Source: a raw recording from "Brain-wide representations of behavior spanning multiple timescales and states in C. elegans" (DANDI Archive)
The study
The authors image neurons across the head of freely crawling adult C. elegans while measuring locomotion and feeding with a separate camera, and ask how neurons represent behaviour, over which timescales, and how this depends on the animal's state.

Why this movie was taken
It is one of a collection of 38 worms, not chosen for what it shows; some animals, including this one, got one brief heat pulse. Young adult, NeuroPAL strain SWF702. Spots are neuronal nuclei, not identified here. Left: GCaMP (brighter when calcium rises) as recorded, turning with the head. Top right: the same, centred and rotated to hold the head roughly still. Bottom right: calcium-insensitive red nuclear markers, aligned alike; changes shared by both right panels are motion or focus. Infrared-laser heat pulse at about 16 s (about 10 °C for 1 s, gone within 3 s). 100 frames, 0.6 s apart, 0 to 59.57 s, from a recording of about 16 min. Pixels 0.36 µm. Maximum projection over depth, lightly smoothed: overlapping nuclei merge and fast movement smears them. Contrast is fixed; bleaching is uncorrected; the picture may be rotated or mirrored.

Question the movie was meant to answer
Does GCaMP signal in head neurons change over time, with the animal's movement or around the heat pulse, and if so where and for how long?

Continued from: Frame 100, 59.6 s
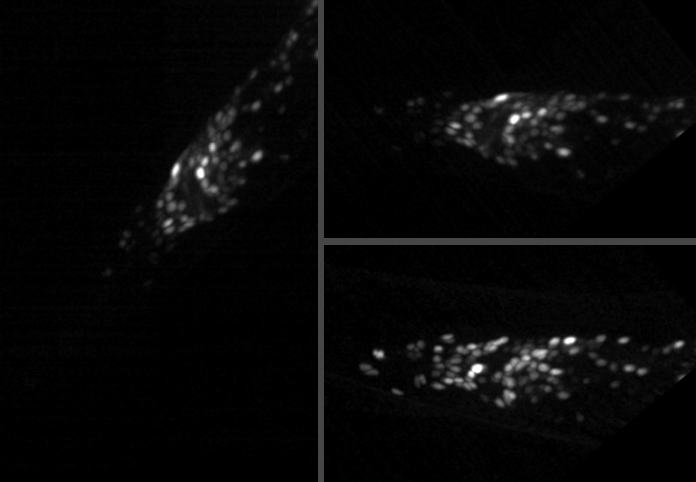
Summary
The worm's head ganglia surround the nerve ring, where neurons combine sensory input with behavioural state and drive head and body-wall muscles. The animal's speed record has it reversing from 0 to 14.4 s, and bends repeatedly passed from the cord into the ganglia as expected. It then arched its head dorsally and crawled forward until about 18 s, when nuclei smeared most strongly and it reversed again, probably an escape from the heat. Further reversals at 30.7 to 38.5 s and from 46.3 s alternated with forward crawling. Pumping fell from 1.4 per second at the start to 0.4 over 12 to 18 s and almost none afterwards, so the decline began before the heat.

Two neighbouring nuclei just ahead of the ring, about 3 µm apart, followed crawling direction. The weakly red one was bright in reversals and dim in forward crawling. The strongly red one did the opposite, except in the brief forward bout before the heat, when it stayed dim. A nucleus at the ventral edge of the ring followed more slowly. One just behind the ring stayed bright.

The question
Yes, GCaMP changes, mostly with movement. The strongly red nucleus fades over the first 4 s of the clip, rises at 27.7 to 30.7 s and 39.1 to 45.1 s, and falls by 33.1 to 34.9 s and 45.7 to 49.3 s. Its weakly red neighbour falls from 15.0 to 17.4 s, recovers by 24 s, falls again in both later forward bouts and recovers as each reversal resumes. These changes begin within about 1 to 2 s of the switch, last several seconds and lack matching red changes. A dorsal-edge nucleus peaks at about 45 s late in a forward run, and a rear dorsal one at 57.2 s.

Heat produces no brain-wide surge. GCaMP drops briefly across the head at 18.1 to 18.7 s, probably because warming dims the indicator; two other heated worms show such a dip and an unheated one does not. The ventral-edge nucleus was as bright at 14.4 to 15.0 s as after the heat, and the one just behind the ring was already bright before it, so neither shows a heat effect. One pulse with an escape cannot separate a small heat response from the reversal.

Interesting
1. The two nuclei just ahead of the ring swap activity at each later change of direction. In other work, AVA, AIB and RIM are active in reversals and RIB, AVB and AIY in forward runs (PMC8570696); whether either cell here is one of these is unknown. The strongly red cell stayed dim in the short forward bout before the heat, so it may need a settled run, or turning may hold it down. Confidence is high for the pattern, low for its cause. NeuroPAL identification and silencing each cell would test it.

2. The weakly red cell is brightest in the first reversal and weaker in each later one, while the strongly red cell reaches about the same height in both later forward bouts. Bleaching alone should lower both, so the reversal signal may adapt, or may have changed after the heat; depth and overlap could also contribute. Confidence is low. Three-dimensional traces over the full recording, compared with unheated worms, would test this.

3. Behind the ganglia, one of two neighbouring nuclei with similar red signal is more than twice as bright in GCaMP at 34.3 s and remains roughly twice as bright or more whenever both resolve, to 56.6 s, in forward crawling and reversal alike. A lasting difference favours expression or a steady calcium level over a movement response. If they are a left–right pair, that is an asymmetry. Confidence is moderate for the difference, low for its meaning. Identification across worms would test it.

